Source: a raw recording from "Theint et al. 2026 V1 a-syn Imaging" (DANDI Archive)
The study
Lewy body dementias involve alpha-synuclein aggregates in cortical neurons and impaired visual perception. The authors inject primary visual cortex (V1) of Thy1-jRGECO1a mice with alpha-synuclein pre-formed fibrils, which seed aggregates, or a control solution, and image them awake through a cranial window over the following months, with or without visual stimuli.

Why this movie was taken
It is one of many recordings of spontaneous activity, made to compare treatments and times. This one is 1 month after injection, in front of a black screen; no gratings are shown. The file does not say whether the mouse got fibrils or control. Two-photon imaging of upper-layer V1, head-fixed. Left: fluorescence of jRGECO1a, a red calcium indicator that brightens in neurons and their processes when they fire; it does not report aggregates. Right: the same field as rise above baseline (dF/F, black 0%, white +85%; baseline is each pixel's 30th percentile in this clip); faint flickering grain is photon noise. Pixels 1.1 µm. 150 frames, 0.4 s apart (four 10 Hz frames averaged), 0 to 59.6 s, an excerpt of a longer recording. Rigidly aligned; motion in depth and bleaching are uncorrected. Contrast is fixed within the clip.

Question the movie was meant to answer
Which neurons and processes are active without visual stimulation, when, where, and how often?

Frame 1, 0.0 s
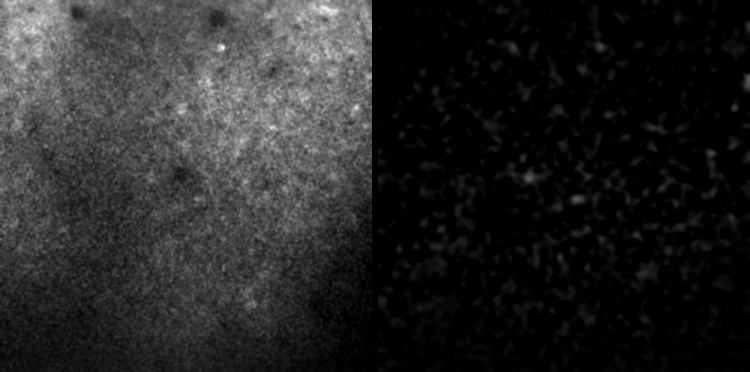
Upper-layer V1 is a dense mesh of pyramidal cell bodies, dendrites and axons, threaded by blood vessels and interneurons. Under the Thy1 promoter, jRGECO1a is made mainly by excitatory pyramidal neurons [PMC6181368]. When such a cell fires, voltage-gated channels let calcium in, the indicator binds it and brightens, then fades as pumps clear the calcium. In V1 of anaesthetised Thy1-jRGECO1a mice the signal halves in only about 110 to 180 ms [PMC6181368], so a transient that lasts several 0.4 s frames usually needs continued firing. A frame also merges closely spaced spikes, and single spikes may be missed. With only a black screen, activity should come mostly from recurrent cortical input, thalamic drive and arousal or movement signals. The recording asks which elements fire on their own; seeded alpha-synuclein could alter this, but the treatment here is unknown.

The network is largely quiet at this moment. Resting indicator fills the neuropil as a diffuse glow with a few brighter small profiles, while the dark round gaps are probably vessels or unlabelled somata. Resting brightness falls off across the field, perhaps from uneven expression, overlying vessels or window optics, so weak events will be harder to detect in the dim parts. Only a few compact spots rise modestly above baseline, and they could be small processes or somata with residual calcium; one frame cannot separate the faintest from photon noise. No population-wide event is under way.

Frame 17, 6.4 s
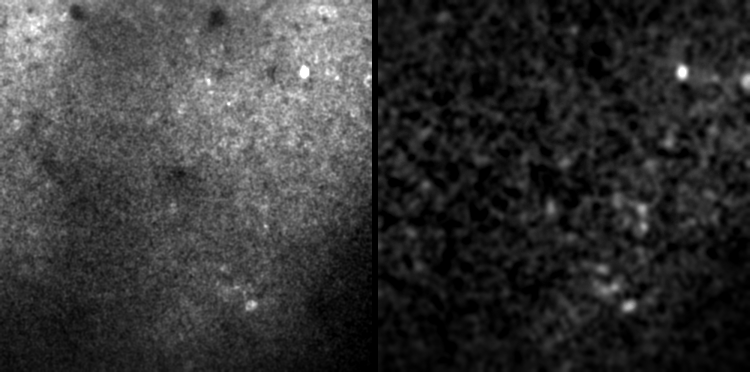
Spontaneous firing here is sparse and asynchronous: small sets of neurons take turns, with no wave crossing V1. A cell near the left edge brightens by 0.8 s and is still raised at 2.0 s, while a cell on the opposite edge is strongly raised at 1.6 and 2.0 s. Other cells on that side peak at 2.0 and 3.2 s, then modest rises appear centrally. Some sites repeat: one central profile is raised at 1.2 and again at 4.8 to 5.2 s, and the right-edge cell bursts a second time at 6.0 s, which suggests separate bouts.

By 6.4 s an upper-right, soma-sized profile shows a rise as strong as any so far, probably a burst whose calcium summed within the frame. It was only weakly raised at 1.2 s. Far from it, several neighbouring profiles rise together, perhaps through shared recurrent input, or as parts of fewer cells. Ring-like profiles suggest somata with indicator-poor nuclei, so some of the small spots are cell bodies. The slight diffuse lift at 1.2 and 6.4 s could be neuropil activity, but depth motion could also cause it.

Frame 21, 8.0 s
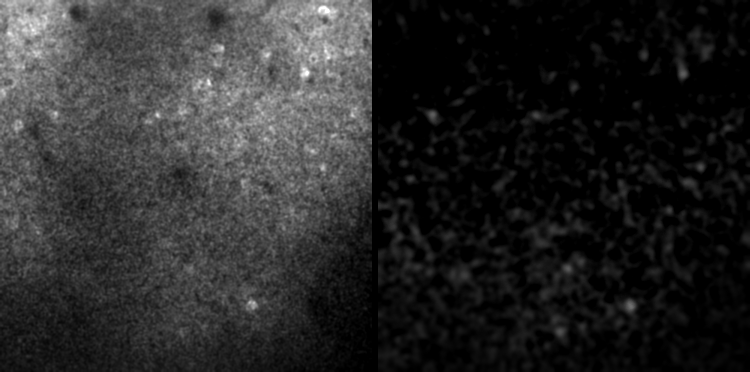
The strongly active upper-right cell keeps firing for about a second and then stops. Its rise is nearly held at 6.8 and 7.2 s and drops close to baseline by 7.6 s. This indicator halves within about 0.2 s in Thy1 mice [PMC6181368], so clearance alone would have dimmed it sooner, and continued spiking up to about 7.2 s fits better. The cluster that rose together at 6.4 s has mostly faded by 6.8 s, so its shared drive was probably brief. Other cells take brief turns: one on the left at 6.8 to 7.2 s, another below it at 7.6 s.

One ring-shaped soma beside that cluster stays modestly raised through 8.0 s. Resting somata elsewhere show that the plane has moved to a depth where this cell is in focus, so its persistence probably owes more to focus than to firing.

From 7.6 s the neuropil falls below baseline across the upper field while ringed somata sharpen in raw fluorescence without a matching rise. That pattern fits a shift in depth, probably from animal movement, better than silencing of the network. The shift may also have sharpened the burst cell's apparent end, and it makes depth motion likelier for the earlier diffuse lifts.

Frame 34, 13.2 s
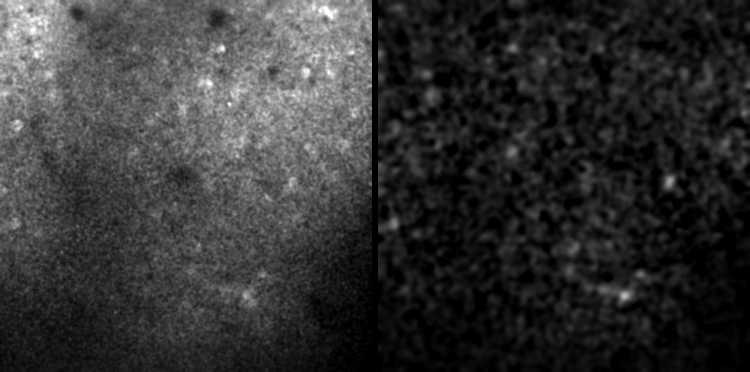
Two neurons about 30 µm apart now fire in repeated bouts, partly together. Both are raised at 8.8 and 10.4 s, with only one weakly raised at 9.6 s, but their activity separates later: one dominates at 12.4 s and the other at 13.2 s. They are therefore probably distinct cells with some shared recurrent input, though plane shifts could exaggerate the alternation. Elsewhere, turns are brief. A left-edge cell peaks at 9.6 s and is near baseline at 10.4 s; an upper-left burst that is strong by 11.2 to 11.6 s, with weaker activity beside it and across the field, largely clears by 12.4 s.

The ringed soma raised at 8.0 s is near baseline by 8.8 s, as the plane leaves the depth where it is in focus. By 13.2 s a smaller profile next to it brightens with a faint extension, perhaps a dendrite or neighbouring cells. The diffuse neuropil lift at this moment could be synaptic activity or another depth shift.

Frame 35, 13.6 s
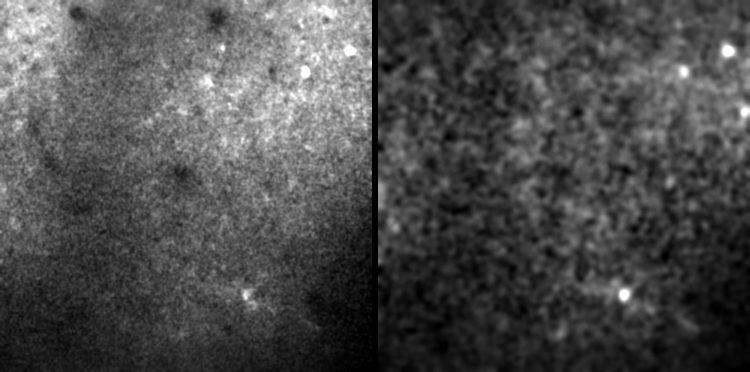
V1 shifts from cells taking turns to a brief coincident event: within one 0.4 s frame, three separate neurons on the upper right go from near baseline to strong calcium rises, probably bursts. At the same time, the lower profile that was already rising at 13.2 s strengthens, and a faint broken streak runs out from it, perhaps an active dendrite or axon. The four spread over almost 300 µm, too far to be one cell body, so shared recurrent input or an arousal or movement signal probably recruited them. Their order within the frame cannot be resolved. Recruitment is selective: most somata show no comparable rise, and the mid-right cell active at 13.2 s is fading.

The neuropil also lifts across the field, by about 16% over the previous frame and most on the upper right, consistent with many axons and dendrites active together. The resting somata keep the same overall pattern from 13.2 to 13.6 s, so the lift is better explained by activity than by a depth shift, although a shift too small to change that pattern cannot be excluded.

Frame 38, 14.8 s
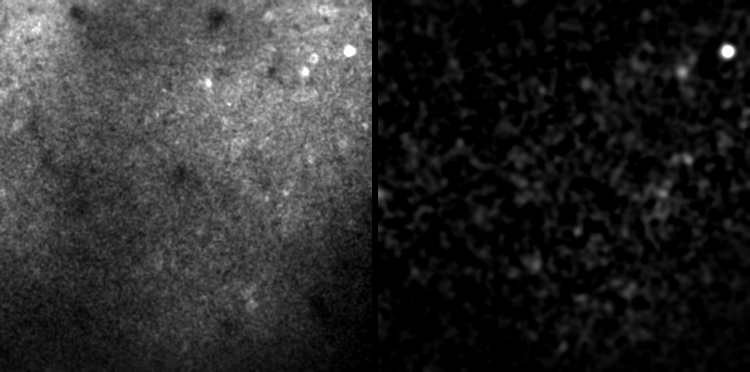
The coincident event breaks up because its members stop firing at different times, so a shared trigger probably started it while each cell's own drive set its duration. The upper-right neuron strengthens through 14.0 and 14.4 s and is still strongly raised at 14.8 s, over a second after onset, which means continued spiking, since this indicator halves within about 0.2 s in Thy1 mice [PMC6181368]. Its neighbour peaks at 14.0 s and is much weaker by 14.8 s, while the right-edge cell declines from 13.6 s onward. The lower cell falls stepwise to near baseline, and its streak is lost by 14.0 s. At 14.4 s a few other profiles, upper-central and lower, take a single-frame turn, so recruitment was staggered as well as selective.

The neuropil stays raised at 14.0 s, eases at 14.4 s, then drops by about 14% across the field at 14.8 s. Calcium clearance can be that fast with this indicator, and the resting somata show no clear change of plane, so the drop probably reflects the shared synaptic activity ending. A ringed soma near the active pair stands out more at 14.8 s, so a small depth shift may add to it.

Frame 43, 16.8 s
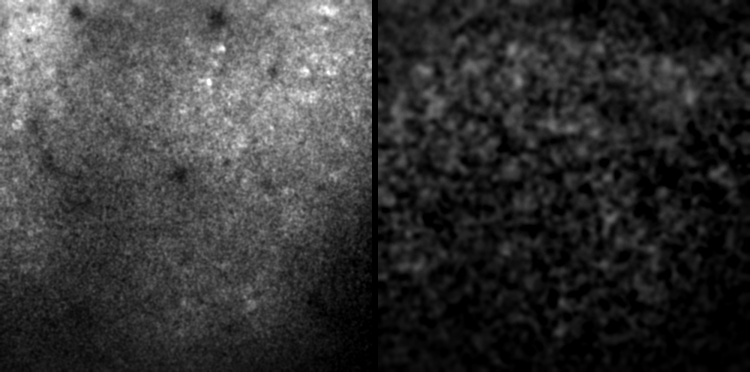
The last member of the coincident event tapers off, and V1 goes back to cells taking brief turns. The upper-right neuron, still strong at 14.8 s, weakens at 15.2 s, is faint at 15.6 s and cannot be told from background by 16.0 s. This fall over about a second is slower than the indicator's own decay in Thy1 mice, which halves within about 0.2 s [PMC6181368], so the cell probably kept firing at a declining rate. A mid-right soma, one of the pair that fired in bouts earlier, peaks at 15.2 s and is only weakly raised by 15.6 s, so it probably fired a short burst. At 16.4 s two neighbouring profiles on the left, one upper-central and a weaker one near the bottom take modest single-frame turns, and no spread between them is resolved.

By 16.8 s those compact rises have faded while the upper neuropil, climbing since 15.6 s, reaches its broadest lift. The resting somata hold the same overall pattern throughout this climb, so low-level activity in axons and dendrites is likelier than a depth shift, although slow changes in focus cannot be excluded.

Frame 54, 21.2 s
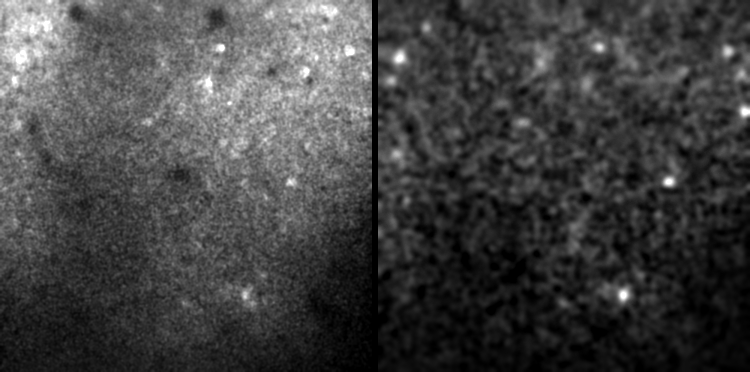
V1 swings from sparse turn-taking, through a near-silent spell, into a second coincident event that calls back neurons from the first. A left-edge soma bursts most strongly at 17.2 s and is joined at 17.6 s by an upper-right soma, which is only modestly raised by 18.4 s. By then a central-right cell, with a faint extension that may be a dendrite, and a lower-left cell have taken over, and both are near baseline by 19.2 s. A single mid-right soma bursts at 20.0 s, and by 20.4 s almost nothing stands out.

Recruitment is staggered. At 20.8 s the lower cell of the first event, two mid-right neighbours and an upper-left cell rise; by 21.2 s the right-edge cell and a second upper-left cell join, and the upper-right neuron is rising. The lower, right-edge and upper-right cells occupy the same places as members of the first event, and a short streak again runs out from the lower cell, probably the same dendrite or axon. A recurring set this widely spaced suggests shared recurrent input or a common arousal signal more than local spread.

The neuropil lifts too, and the plane shifts at onset as the lower ringed soma dims, so depth motion may contribute to the lift.

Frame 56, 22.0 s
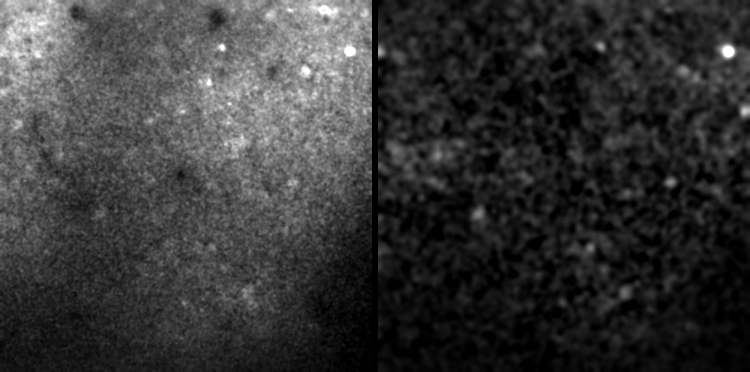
The second coincident event now breaks up like the first, with its members leaving at different times and the same neuron outlasting the rest. The upper-right neuron that lasted longest before, only moderately raised at 21.2 s, climbs to one of the strongest rises in the field at 21.6 s and stays strong at 22.0 s, so it was still spiking as others stopped. Its neighbour from the first event, the soma between the upper-centre and upper-right cells, joins clearly at 21.6 s and fades by 22.0 s. All four members of the first event have therefore fired again, which argues for a recurring ensemble. The right-edge cell holds through 21.6 s, then weakens, while the upper-left cell is already faint at 21.6 s.

The lower cell weakens stepwise. A faint streak near it at 21.6 s, possibly an active dendrite or axon, is lost by 22.0 s. The mid-right cell drops to near background, then is modestly visible again; with the resting somata unchanged, renewed spiking is likelier than a depth shift. The neuropil brightens at 21.6 s and falls by about 13% at 22.0 s, again without a measurable change of plane, so it probably reflects synaptic activity ending. A lower-left profile takes a modest new turn.

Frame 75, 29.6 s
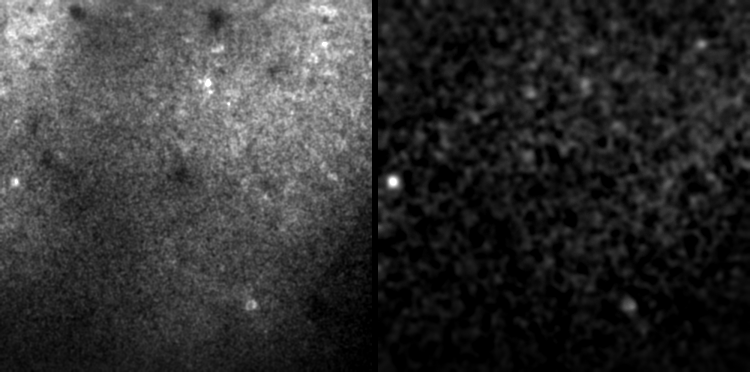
V1 returns to turn-taking, interrupted by a smaller coincident event confined to the right side. The mid-right cell of the last event fires again at 22.4 s, and the upper-right neuron's calcium has cleared by 23.2 s. A ringed soma near the right edge is raised then, followed by two mid-right neighbours at 24.4 s. At 24.8 s both strengthen and a central-right soma bursts with them as the right-edge soma rises again: four neurons active together, none of them a clear member of the recurring set. By 25.6 s only the lower mid-right neighbour is still raised, so they probably share input but keep separate spiking. Scattered modest rises at 27.2 s, then brighter left-side ones at 27.6 s, give way to a strong central-right burst at 28.0 to 28.4 s. That cell is near baseline by 29.6 s, when a distant left-edge soma bursts instead.

A lower ringed soma is raised from about 25 to 29.6 s. Its brightening follows a slow return of the plane to the depth where its ring is in focus, so focus probably explains most of it; a brief peak at 29.2 s stands above this and may be real firing. The broad neuropil lift at 25.6 s and its drop by 28.4 s may partly reflect depth motion.

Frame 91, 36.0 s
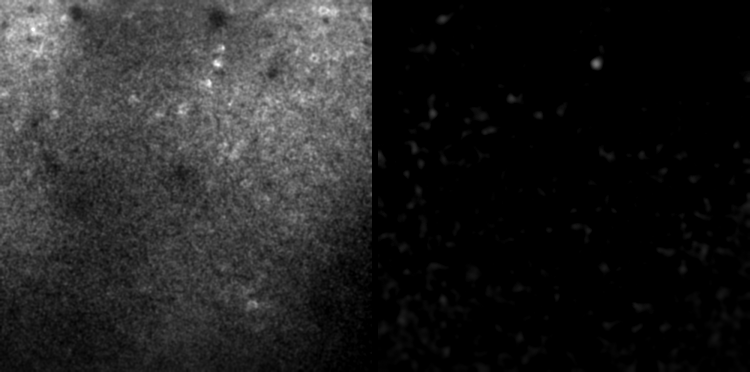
V1 stays in sparse turn-taking. The left-edge soma has cleared its calcium by 30.8 s, and a central-right soma bursts at 31.6 s, is still raised at 32.4 s and is near baseline by 32.8 s. A mid-right soma bursts at 32.4 s and is weaker at 32.8 s, when several scattered cells, the clearest in the upper left and left of lower centre, are modestly raised with it. They are much weaker than in the earlier coincident events, and the neuropil lifts with them, so a shift in plane or weak shared drive could explain them. By 34.8 s a left soma and a right-edge soma take modest turns, and at 35.6 s an upper-left soma and two upper-central ones do.

The lower ringed soma varies modestly from 30.8 to 34.8 s and dims by 36.0 s. Because these changes largely follow how well the plane suits its ring, they are weak evidence for intermittent firing.

At 36.0 s nearly the whole neuropil is below baseline while several resting somata stay sharp, so a depth shift is likelier than network silencing, although a lull in synaptic activity may add to it. One upper-centre profile stands out against this drop, from either a modest burst or movement into focus.

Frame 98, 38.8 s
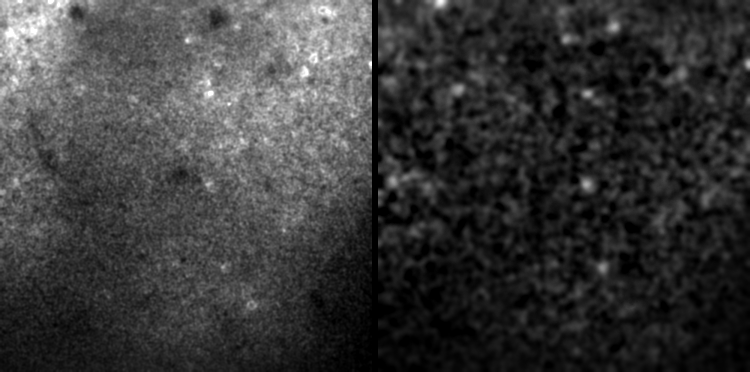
V1 goes from a near-silent spell back to single-cell bursts, then to a loose, weaker co-activation of scattered cells. The upper-centre profile is almost gone by 36.4 s, so its rise was brief, and the neuropil stays below baseline through 36.8 s. At 37.6 s an upper-right soma bursts strongly. By 38.0 s its ring is still in focus but its signal is only modest, so rapid calcium clearance after a short burst fits better than loss of focus. A central soma beside a dark gap, probably a vessel, then peaks at 38.4 s and remains moderately raised at 38.8 s.

At 38.8 s rises appear along the top, at the right and left edges and in the lower centre. Shared recurrent or arousal drive could recruit cells this far apart, but the neuropil lifts as the plane moves back toward its earlier depth, so motion may contribute. The lower ringed soma regains a sharp ring with hardly any rise yet, so focus does not account for every detail of its signal.

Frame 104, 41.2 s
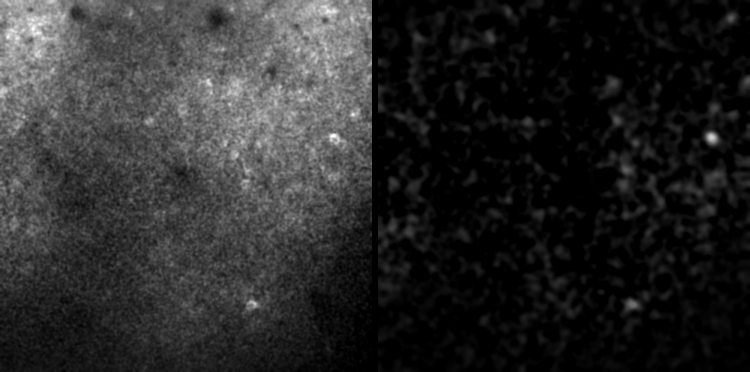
V1's activity narrows mainly to a few neighbouring neurons on the right taking turns, rather than growing into another broad coincident event. The loose co-activation fades by 39.2 s, when a mid-right cell briefly rises. A right-edge soma starts rising at 39.6 s and bursts strongly at 40.0 and 40.4 s. It is near baseline by 40.8 s, just as a separate soma about 37 µm away becomes the strongest. Shared recurrent input could link them, but one handover does not show that the first cell drives the second. A distant central cell has a probable burst at 40.4 s and is only weakly raised by 40.8 s, when another central-right cell takes a turn.

The lower ringed soma is raised from 39.6 to 40.8 s and modestly so at 41.2 s. This rise trails the plane's return by less than a second and fades as the plane leaves again, so focus probably explains most of it; some low-rate spiking remains possible.

By 41.2 s most neuropil has dropped below baseline, probably through another depth shift. The newer right-side soma weakens but survives it, so calcium clearance and loss of focus may both contribute.

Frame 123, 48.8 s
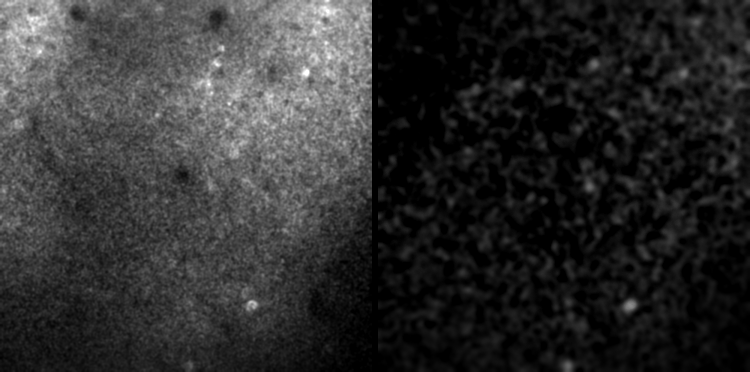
V1 alternates between near-silence and weak, scattered co-activation, with no cell dominating. The right-side soma's calcium has cleared by 42.4 s. At 43.6 s two mid-right neighbours and several upper-central profiles rise modestly and the neuropil lifts; shared drive may recruit them, though a plane shift may add to it. These companions have faded by 44.8 s, when one upper-right cell begins a weak turn that peaks at 45.2 s together with a left-edge cell. At 46.4 s an upper-left-of-centre cell is raised, and at 46.8 s a mid-right soma that had burst earlier fires again, with modest rises in a central cell and two upper-left ones. Almost all are gone by 47.2 s, and only an upper-centre soma rises, at 48.4 s.

The lower ringed soma is bright at 43.6 s, weaker at 47.6 s and bright again at 48.8 s. It brightens whenever the plane sits at the depth of its ring and dims when the plane leaves, so focus probably accounts for most of these apparent bouts, and its own firing cannot be counted.

The neuropil drops at 42.4 and 47.6 s while top-right ringed somata stay sharp, so depth shifts probably deepen these apparent silences.

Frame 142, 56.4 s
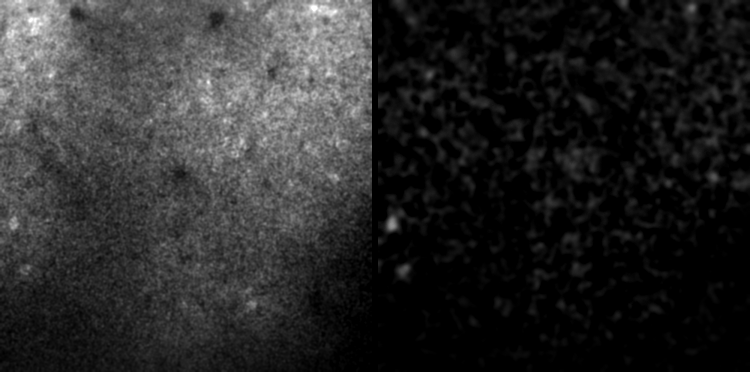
V1 stays in sparse turn-taking, and two left-edge somata now fire together twice. A mid-right soma bursts at 49.6 s as the upper left-edge soma begins to rise; at 50.0 s its lower partner joins. Both are near baseline at the sampled moments from 51.2 to 55.2 s and rise again by 56.0 to 56.4 s, the upper one more strongly each time. They lie about 50 µm apart, so repeated co-activity suggests shared input more convincingly than one coincidence would, although a recurring focal plane could also bring both into view.

The neuropil falls by about a fifth over 50.0 and 50.4 s and stays low for some four seconds while upper-centre somata stay sharp. The plane shifts at the same time, and the lower ringed soma dims with it, so depth motion is likelier than silencing. One upper-centre soma rises clearly above its already raised level at 54.0 s despite the low neuropil, as a right-edge cell also rises. At 55.2 s the mid-right soma that fired in bouts during the first part of the movie bursts again while a neighbour rises modestly. The burst has cleared by 56.0 s as the neighbour peaks, and the neighbour remains faintly raised at 56.4 s, so the two are probably separate cells.

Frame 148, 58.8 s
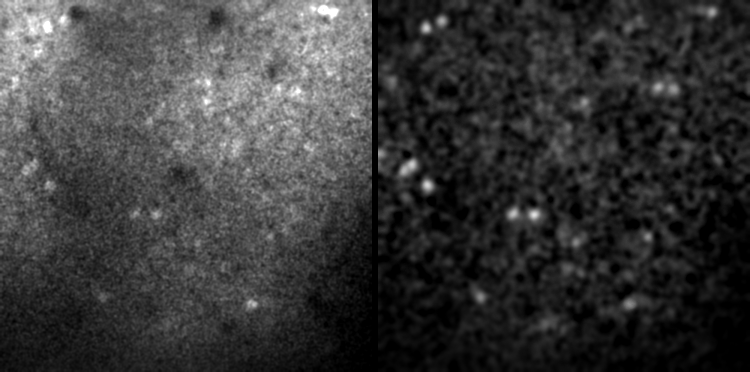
V1 goes from a near-silent spell into a third broad co-activation, built over more than a second rather than in one frame. The upper left-edge soma strengthens at 56.8 s as its partner fades, so their firing separates. An upper-left profile rises too, with a faint extension that may be a dendrite. All are gone at 57.2 s, when neuropil drops nearly everywhere, so a depth shift probably hastens their loss.

From 57.6 s several neurons fire. A soma left of centre stays raised through 58.8 s, with one close neighbour active at 57.6 s and a different one at 58.8 s: local input may be shared, but partners change. A left soma bursts at 57.6 and 58.4 s and is much weaker between. The top-left cell peaks at 58.0 s.

At 58.8 s other left, upper-right and lower cells join. None of the four neurons shared by the first two events is a clear member, so a different set is recruited, or those cells now lie out of plane. The lower ringed soma is about as bright as at 57.6 s, as expected from the plane returning to its depth. Arousal or recurrent drive is plausible, although the broad neuropil lift may include plane motion.

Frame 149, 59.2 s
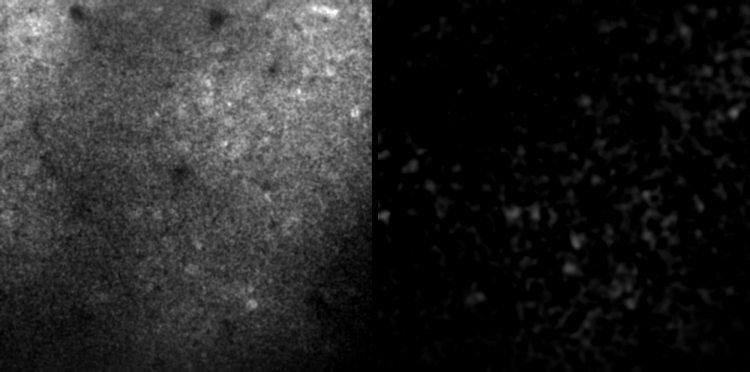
The third co-activation seems to end within one frame, but a movement of the brain probably cuts it short more than the neurons do. The bursting left somata, the pair left of centre and the upper-right neighbours all drop to weak or undetectable rises together, whereas members of the first two events left at different times. The neuropil falls by about 15% at once, most on the upper left. In raw fluorescence the top-right somata smear into a streak, the left-of-centre pair blurs and other small profiles sharpen, so the plane has probably shifted. The pair and left somata keep faint residual rises, so calcium clearance and loss of focus cannot be separated here.

The lower ringed soma remains recognisable but dims a little, as expected if the plane moves off its depth.

All three broad events have now been followed by a neuropil drop. The first two drops came without a measurable change in the resting somata, and this indicator clears fast enough to explain them, so they probably mark shared activity ending. Here movement is likelier. Movement or arousal could recruit neurons and displace the tissue, but no behavioural trace is available to decide.

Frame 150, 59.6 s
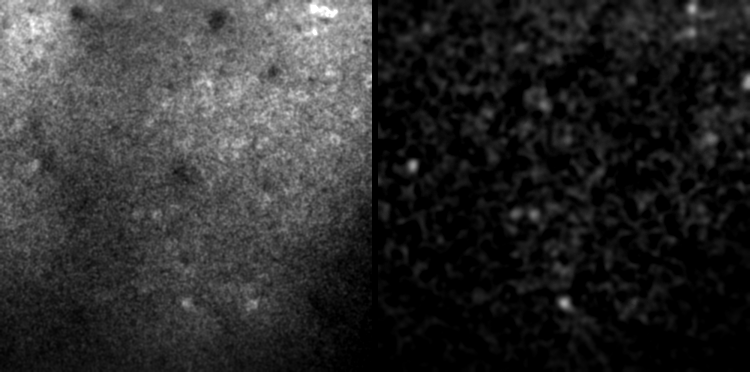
Members of the third co-activation reappear within one frame, so the plane shift at 59.2 s probably hid their calcium signals and did not mark the end of their activity. The pair left of centre is distinct and modestly raised again, and a left soma is clearly raised. Because this indicator clears within a few hundred milliseconds, a few new spikes are at least as likely as residual calcium returning to focus.

A lower-centre soma and a right-edge cell, both near background at 59.2 s, now show the strongest rises, and top-right somata rise more modestly. Firing or refocusing could account for these, especially the top-right cells, which had smeared. The lower ringed soma shows no clear rise.

The clip ends with scattered cells active and only weak neuropil signal. Over the minute, V1 mostly showed brief, sparse bursts, a few recurrent cells and three broader co-activations, the first two sharing four neurons. The extent of the third, and of most later neuropil changes, remains uncertain because of depth motion.

